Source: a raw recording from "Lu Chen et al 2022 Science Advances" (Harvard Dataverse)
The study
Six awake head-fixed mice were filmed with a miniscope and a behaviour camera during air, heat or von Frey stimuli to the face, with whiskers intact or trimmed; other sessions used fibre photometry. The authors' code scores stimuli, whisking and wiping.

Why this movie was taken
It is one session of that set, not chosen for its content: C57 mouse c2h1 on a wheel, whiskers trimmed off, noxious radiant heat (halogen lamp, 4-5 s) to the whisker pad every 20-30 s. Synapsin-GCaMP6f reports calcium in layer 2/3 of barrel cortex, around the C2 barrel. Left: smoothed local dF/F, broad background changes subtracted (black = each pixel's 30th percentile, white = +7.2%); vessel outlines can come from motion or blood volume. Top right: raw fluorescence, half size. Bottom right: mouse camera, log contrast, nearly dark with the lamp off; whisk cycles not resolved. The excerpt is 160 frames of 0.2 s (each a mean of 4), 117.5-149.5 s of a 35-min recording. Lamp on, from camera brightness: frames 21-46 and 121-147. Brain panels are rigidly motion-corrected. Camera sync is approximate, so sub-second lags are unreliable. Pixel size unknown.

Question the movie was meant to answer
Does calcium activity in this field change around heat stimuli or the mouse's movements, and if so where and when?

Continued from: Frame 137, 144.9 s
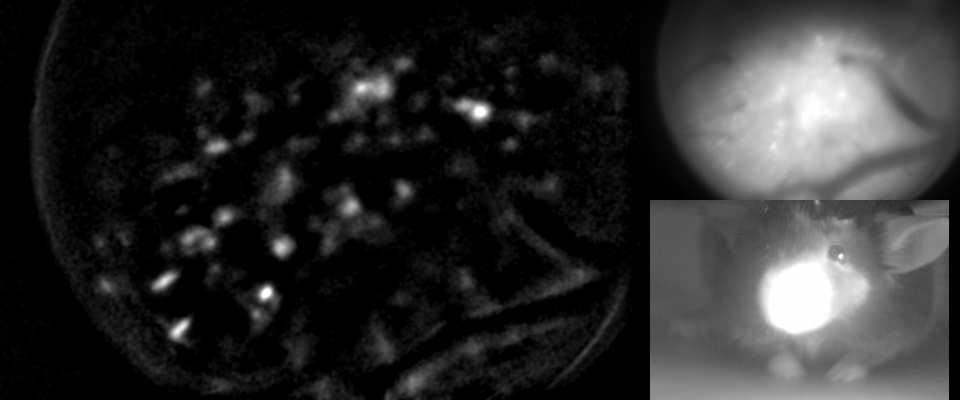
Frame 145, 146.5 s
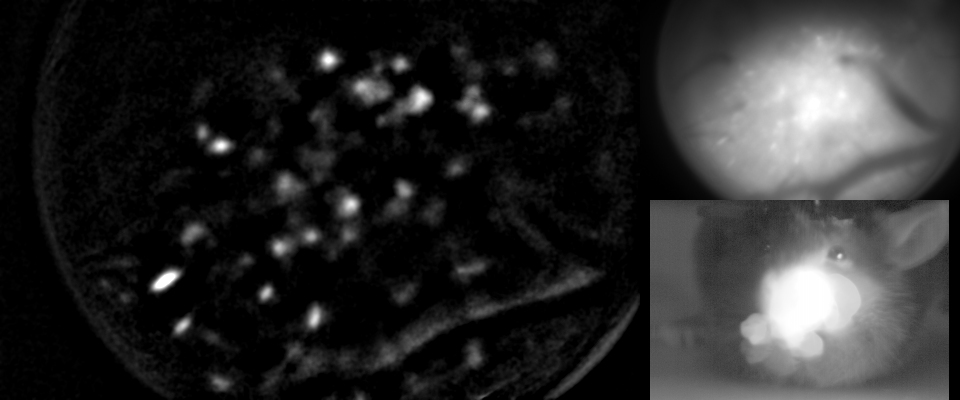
The mouse begins wiping its heated face, about 4 s after the lamp came on, close to the delay in the first trial. That repeat strengthens the case for a nocifensive response, with warming skin gradually recruiting nociceptors and then brainstem motor circuits. The wipe starts one-sided: the forepaw on the lit side lifts at 145.7 s and works the lower snout over 145.9-146.3 s while the other stays low, and both paws are at the snout by 146.5 s with the lamp still on. The first wipe also began with one paw over the lit cheek.

Layer 2/3 neurons again peak before the lift. By 145.5 s a left-hand pair, the elongated lower-left group and a spot right of centre have strengthened with both paws planted, and the bright share of the field reaches 1.6%, the highest of this trial so far. Wiping cannot have started this activity; heat input, arousal, the paw shift before it or movement preparation could have.

During wiping, the field-wide raw signal falls, then recovers by about 3% at 146.3-146.5 s as an upper-edge spot and a central one rise, while the upper-right group and several others fade. Touch may add to this turnover, but the rise is much smaller than the one before the wipe. Vessel bands shift at 145.9 s, so brain motion may exaggerate some fading.

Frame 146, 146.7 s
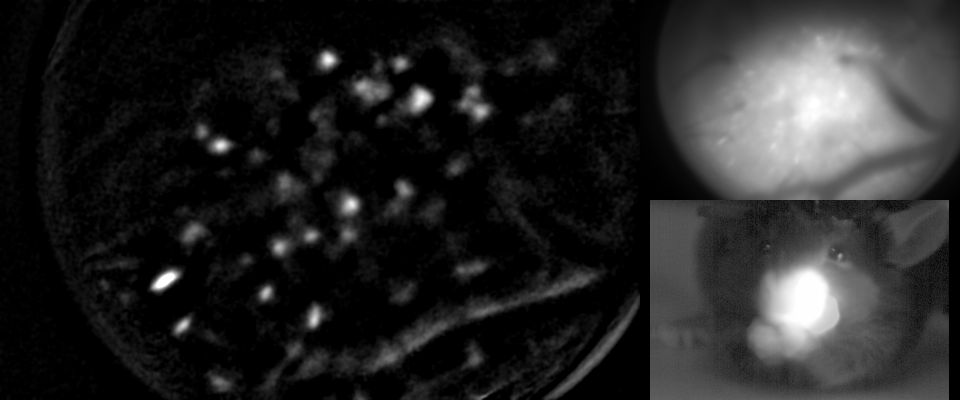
Layer 2/3 neurons hold their pattern while the mouse keeps working its paws at the lower snout and the lamp begins to shut off. The face, ear and surroundings all darken and the lit patch on the snout shrinks, so radiant heating is falling. Skin cools more slowly than the light fades, so nociceptors may still be firing. The paws, separated at 146.5 s, now form a closer, blurred group beneath the snout. That fits the wipe carrying on through the start of lamp offset, though one averaged moment cannot show the stroke's direction.

The elongated lower-left group, the upper-edge spot and the central one keep nearly the same strength, and the small dimming in a few groups is within flicker. Neither the falling light nor this part of the wipe has therefore visibly changed the ensemble so far. Calcium clearance and approximate sync could hide a brief change in firing, so the next second or so will be more telling.

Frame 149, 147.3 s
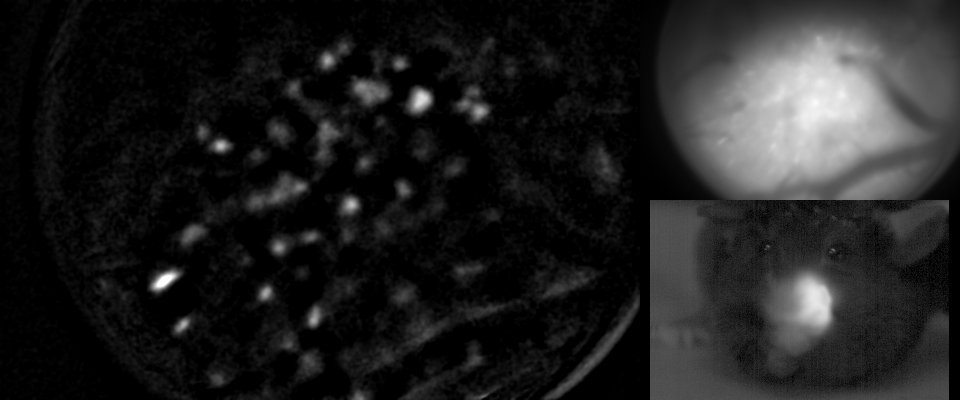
The mouse carries its wipe on past the heat, cycling its forepaws quickly as the lamp dies down. The paws are together below the snout at 146.9 s. By 147.1 s one appears beside the snout while paw outlines overlap lower down, and by 147.3 s a paw is back against the snout. The overlap within one averaged moment means that strokes take 0.2 s or less, too fast to count here. That fits a brainstem-patterned rhythm, which residual nociceptor firing in warm skin could sustain, though grooming could be taking over.

Layer 2/3 neurons shift modestly. The upper-edge and central spots that rose during the wipe now fade, as expected after brief bursts, while the elongated lower-left group stays strong. From 147.1 s an elongated patch left of centre and several fainter upper-central spots rise and persist, possibly from paw touch or turnover. These are diffuse, and the large-vessel band weakens with them, so a focus shift may contribute. No field-wide surge accompanies heat offset.

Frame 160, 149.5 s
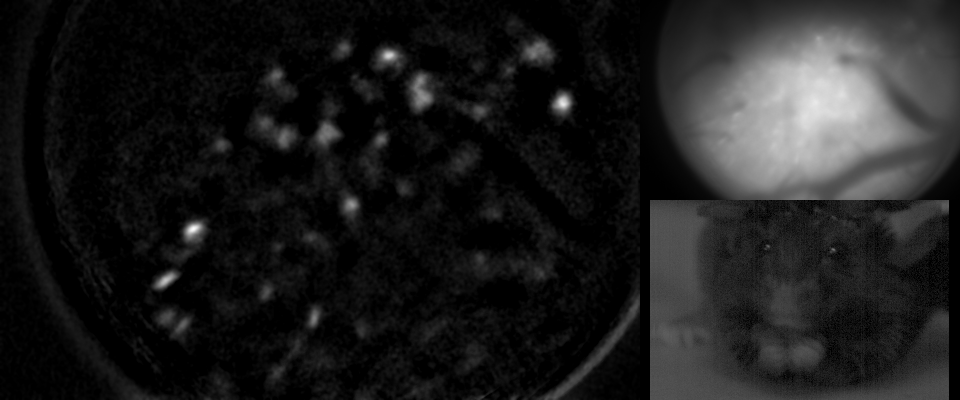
Layer 2/3 neurons reorganise again as the mouse briefly pauses, then resumes face strokes with the lamp's glow dying away. The paws rest under the chin at 147.5-148.1 s, and several left-of-centre, upper and far-right groups strengthen by 148.1 s, some faintly visible at 147.7 s. This is the fourth pause in face strokes to bring a rise, after those at 127.6, 135.4 and 140.4 s, but it is small, the raw fluorescence is falling, and the vessel and rim outlines shift too, so refocusing may exaggerate it.

The paws sweep the face again from 148.3 s, meet under the chin at 148.9 s, sweep once more at 149.1 s and return by 149.5 s. Residual nociceptor firing or grooming could drive this bout. One far-right spot and one upper-edge spot brighten further by 149.1 s, so strokes do not suppress all cells, which weakens simple release from movement suppression. Meanwhile the elongated lower-left group and much of the central and lower field fade.

Across both heat trials, neurons are recruited most strongly during heating, around forepaw repositioning and before the wipe; two trials cannot separate heat from movement, touch or arousal.

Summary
Layer 2/3 neurons of barrel cortex can combine whisker-pad input with motor and arousal signals, while heated nociceptors can recruit brainstem circuits for wiping. Here small neuronal ensembles took turns being active throughout, including before any heat (117.5-121.3 s), but the two strongest activations both came during heating.

In the first trial (lamp on from about 121.3 s), raw fluorescence rose across the field from 121.9 s, a forepaw was repositioned at 123.1-123.5 s, and a wide patchy ensemble grew to the excerpt's peak at 124.9-125.3 s with the paws still. Wiping began at about 125.6 s. After a rest, face strokes resumed from 128.6 s and continued in bouts to about 139.0 s, probably shifting into grooming. Activity rose again in the pauses, to about half of that peak.

In the second trial (from about 141.7 s), neurons rose at 142.3-143.1 s, and the paws were repositioned at 144.1-144.9 s with the largest field-wide brightening (about 12%). Spots peaked at 145.3-145.5 s, and wiping began at about 145.7 s. Strokes outlasted the lamp.

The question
Yes, it changes around both, but the cause stays open. The share of the field that was bright reached 2.2% at 125.3 s and 1.6% at 145.5 s during heating, against at most 1.2% between trials, 1.3% at the start and 0.4% at the first lamp onset. The active spots were scattered across the left, central and upper field. Both peaks came before or just as the paws left for the face, so wiping cannot have started them; other changes followed the ends of strokes (127.6, 135.4, 140.4 and 148.1 s).

The movie does not show that heat itself drove the peaks, since each followed forepaw repositioning. In matching excerpts from three other trimmed mice the picture is mixed. One showed a strong rise while stroking through its first heating and none when still in its second. Another brightened a cluster in its first heating while apparently still. The third showed no clear change at lamp onset. Two trials, unresolved whisking, approximate sync and refocusing prevent firm attribution.

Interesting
1. Part of the first trial's ensemble returned only late in the second: 8 of 28 spots (about 4 expected by chance), against 1 in the pauses at 135.4 and 140.4 s. Some cells may be tied to noxious heat or the posture it evokes. Confidence is low with two trials and a similar focus state. Comparing all trials of the session with sham light, and imaging the same cells with two-photon, would test it.

2. The mouse repositioned its forepaws 2-3 s into both trials, then wiped at about 4 s, starting with one paw on the lit side. Warming may recruit a postural response before the wipe. The sequence is clear, its meaning is not. Varying lamp power while measuring skin temperature, with local nociceptor block, should show whether both latencies track heating.

3. All four pauses in face strokes were followed within about a second by new active spots, mostly different cells between the second and third. Release from suppression, delayed touch feedback, arousal or refocusing could explain it. Aligning the full session to stroke offsets with pupil tracking would separate them.

